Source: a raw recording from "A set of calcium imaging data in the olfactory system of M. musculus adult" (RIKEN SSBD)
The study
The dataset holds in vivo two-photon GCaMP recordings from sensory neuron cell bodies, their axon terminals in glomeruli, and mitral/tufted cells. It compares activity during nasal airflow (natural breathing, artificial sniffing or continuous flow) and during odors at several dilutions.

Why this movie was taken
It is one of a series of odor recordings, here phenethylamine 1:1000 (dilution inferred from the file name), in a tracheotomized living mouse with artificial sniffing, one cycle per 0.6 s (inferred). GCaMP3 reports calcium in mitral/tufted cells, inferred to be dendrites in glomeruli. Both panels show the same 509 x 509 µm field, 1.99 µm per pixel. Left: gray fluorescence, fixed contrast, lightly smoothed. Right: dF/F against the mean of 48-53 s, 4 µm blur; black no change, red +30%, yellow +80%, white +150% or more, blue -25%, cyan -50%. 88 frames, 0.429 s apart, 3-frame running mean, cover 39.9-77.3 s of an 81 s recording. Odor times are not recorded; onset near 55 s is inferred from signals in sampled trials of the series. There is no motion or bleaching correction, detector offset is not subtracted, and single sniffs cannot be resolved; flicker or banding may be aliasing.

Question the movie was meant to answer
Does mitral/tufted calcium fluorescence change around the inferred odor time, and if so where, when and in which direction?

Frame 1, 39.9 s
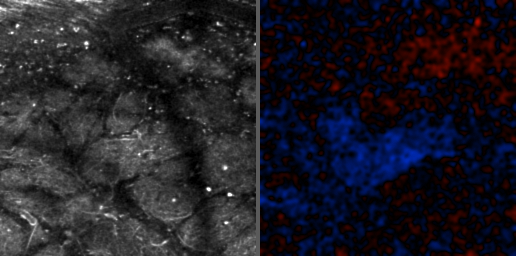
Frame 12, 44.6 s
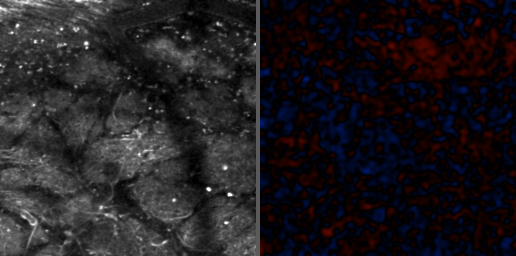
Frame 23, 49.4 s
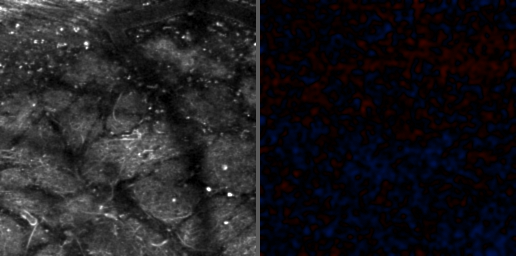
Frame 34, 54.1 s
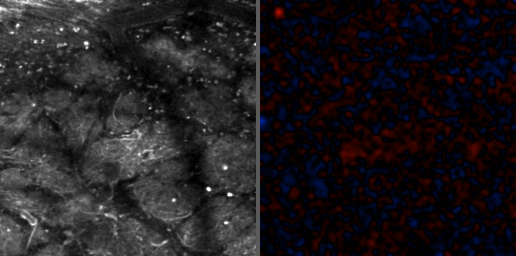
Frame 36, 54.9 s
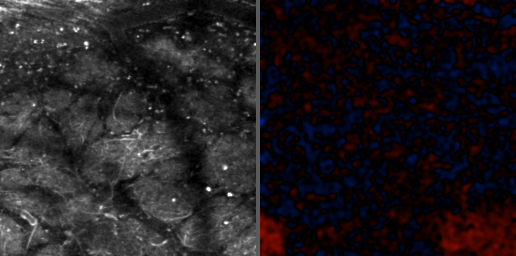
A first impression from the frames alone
Channels that phenethylamine suppresses may be the ones airflow drives, and the displayed pre-odor rhythm is probably strongly attenuated. Seen: the first time point (39.9 s) and the 52.4 s dip pick out the central glomerulus, which odor later suppresses. The corner tip region is repeatedly weakly high before odor and later has the deepest deficit, near -30%. Calculation: a 0.6 s sniff sampled every 0.429 s aliases to about 1.5 s, and a 3-frame mean passes only about 19% of that amplitude. A 2-frame mean at the movie edge would pass about 62%. Shorter averaging could therefore explain why the first frame shows such a strong deficit, and swings of 2-5% could be 10-25% before averaging. Inference: airflow-driven calcium is large enough for its loss to cause much of the odor suppression. Against a complete match, the 39.9 s deficit also covers tissue that odor excites.

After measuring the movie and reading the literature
Odor quiets two glomeruli that pulse with sniffs
Before odor, some relay sites in the mouse smell center pulse about 20% up and down at the artificial sniff rate; in 3 of 3 trials two that phenethylamine darkens lose half or more of that pulse, but two other strong pulsers are not darkened.

First, what is missing: no airflow-off, unaveraged or sensory-axon recording exists here, so "airflow-driven" and the cause of suppression are inferences. Everything below is from three trials of one field and one odor.

The pre-odor flicker is real and at sniff rate. It repeats at 0.284 cycles per frame, where 0.6 s should alias. Lower rows are scanned later, so a true 0.6 s signal must shift phase down the image by 0.72 cycle; the measured shift is 0.73-0.74 in 3 of 3 trials, while a real 1.5 s rhythm or frame-locked artefact fits badly. Noise shows a 3-frame mean cut to 2 frames at the ends. It passes 19% of the rhythm, so displayed swings near 4% mean about 20%. The blue patch at 39.9 s is largely this edge effect: 2-frame averaging predicts -0.085 of the observed -0.136, and the other two trials lack a strong patch.

The rhythm belongs to particular glomeruli, with a repeating map. In the suppressed central glomerulus and lower right corner it falls during odor to 0.36-0.49 and 0.16-0.29 of its former size, more than the dimming itself, then recovers. Mean loss is 1.6-2.3 times amplitude loss, as expected if slow sniff-driven transients were withdrawn (inference). Suppressed pixels carry about twice the rhythm that random placement gives, and resting brightness does not explain this.

It fails as a rule. Of 4 strongly pulsing regions, 2 are suppressed, 1 keeps its mean and 1 is excited. Only 22-25% of high-rhythm tiles are suppressed, and rhythm does not predict depth among suppressed tiles. Of 3 clearly suppressed regions, one pulses weakly.

Lateral movement is very small and bright puncta show no excess rhythm, but sharpness oscillates in two of three bands; pulsing dendrites could do this, and slight depth movement is not excluded. Opposite odor effects in different glomeruli argue against movement as the cause. Lost sensory drive and inhibition from neighbors look alike here.

The probable source paper, Iwata et al. 2017, could not be read; papers citing it describe airflow rhythms. The nearest paper opened, PMC13116878, proposes that basal, partly airflow-driven activity permits graded decreases to odor. PMC8059884 ties most calcium suppression to reduced glutamate input, though less fully in anesthetized mice. What remains is a repeated two-glomerulus measurement of a known kind.

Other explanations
1. Averaging, excerpting or display. The averaging did produce much of the reader's first cue (frame 1 at 39.9 s) and hides about 81% of the rhythm, but cannot create a sniff-rate row phase or odor-dependent loss. Unsubtracted detector offset could bias percentages, especially in dim regions such as the top glomerulus; it leaves each amplitude ratio and the mean-to-amplitude ratio unchanged. About 3% for the rhythm.

2. Movement with each sniff. Lateral rhythm is about 0.01 pixel or less as displayed. Bright puncta show no excess rhythm (34-37 puncta, median 0.03, control 0.06; maximum about 0.32, not traced). Against me: image sharpness does oscillate at the sniff rate in the middle and lower bands (0.10 and 0.04-0.05, controls 0.005-0.018), though not in the top band. Pulsing fine dendrites would do this too, but small depth movement is not excluded. Rhythm falls in some glomeruli while rising from 0.02 to 0.51 in the oval one, which movement alone does not explain. About 4%.

3. Tonic inhibition, with rhythm lost as a by-product. Not separable here from loss of sensory input: about 45% inhibition between glomeruli, 40% reduced sensory input, rest mixed (judgement).

4. Haze from excited neighbors. Central and corner cores give similar or lower odor-period rhythm and deeper suppression, so haze does not create the effect.

5. Resting brightness. Tested now. Brightness does not predict rhythm (tile rho -0.11 to 0.00), and brightness-matched suppressed tiles have rhythm 0.19-0.22 against 0.07. But brighter regions are more suppressed (rho -0.59 in 2 of 2 movies read), so brightness also predicts suppression.

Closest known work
Nearest opened: PMC13116878. Stable, glomerulus-specific basal activity, partly airflow-driven, proposed to permit graded decreases to odor. Same concept; differs in awake mice, a different sensor, and no loss of sniff-rate rhythm during odor in passages read. Left as new here: the measured loss of rhythm beside the mean loss in two glomeruli.

PMC8059884 (opened): calcium suppression in mitral/tufted cells nearly always comes with reduced glutamate input in the abstract. But in anesthetized mice calcium suppression was more frequent than glutamate suppression (1.8% against 0.7%), leaving room for inhibition. Not tied to airflow rhythm in passages read.

PMC7378796 (opened): sniff-locked calcium and voltage without odor; no link to suppression per glomerulus in passages read.

PMC6597857 (opened): cites odor suppression of ongoing activity in about a third of mitral/tufted cells, and says its detection depends on baseline activity. Clean-air responses were rare (9.5% of superficial tufted cells, no mitral cells), unlike here.

PMC11908152 (opened): mitral/tufted glomeruli suppressed more as excitation grows, attributed to inhibition within and between glomeruli.

PMC3027679 (opened): airflow alone entrains mitral/tufted cells in rat; cells changing with flow were not systematically the same for spontaneous and odor activity.

PMC5179112 (opened): background on rhythm without odor.

Iwata et al. 2017 (no PMC id) not opened. Economo et al. 2016 (PMC6474342) not in open collection.

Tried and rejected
Matrix inversion of the running mean: amplifies noise near 1/3 cycles/frame (condition number 146); gain-corrected harmonic fits used instead.

Tile correlation of rhythm with odor response: rho only -0.23 to -0.25, and none significant within the 14-16 suppressed tiles. Controlling brightness leaves -0.27 to -0.29 in the 2 movies read.

Region correlations (15 regions, partly chosen by odor response): rhythm against odor mean -0.53 to -0.67. Change in rhythm against odor mean is 0.96-0.99 but nearly built in, because excited regions also pulse. Among the 6 non-excited regions rho is -0.60, p 0.21.

Phase advance as a mark of unsuppressed glomeruli: rejected. The corner also advances (54-84 ms), as does the excited lower right region (73-85 ms); the central one barely does (1-32 ms).

A universal mean-to-amplitude loss ratio near 2: rejected. It is 2.0-2.6 in the lower left corner, 1.0-2.3 in the top left region, and meaningless in the top glomerulus.

Frame 1 as a special biological event: rejected.

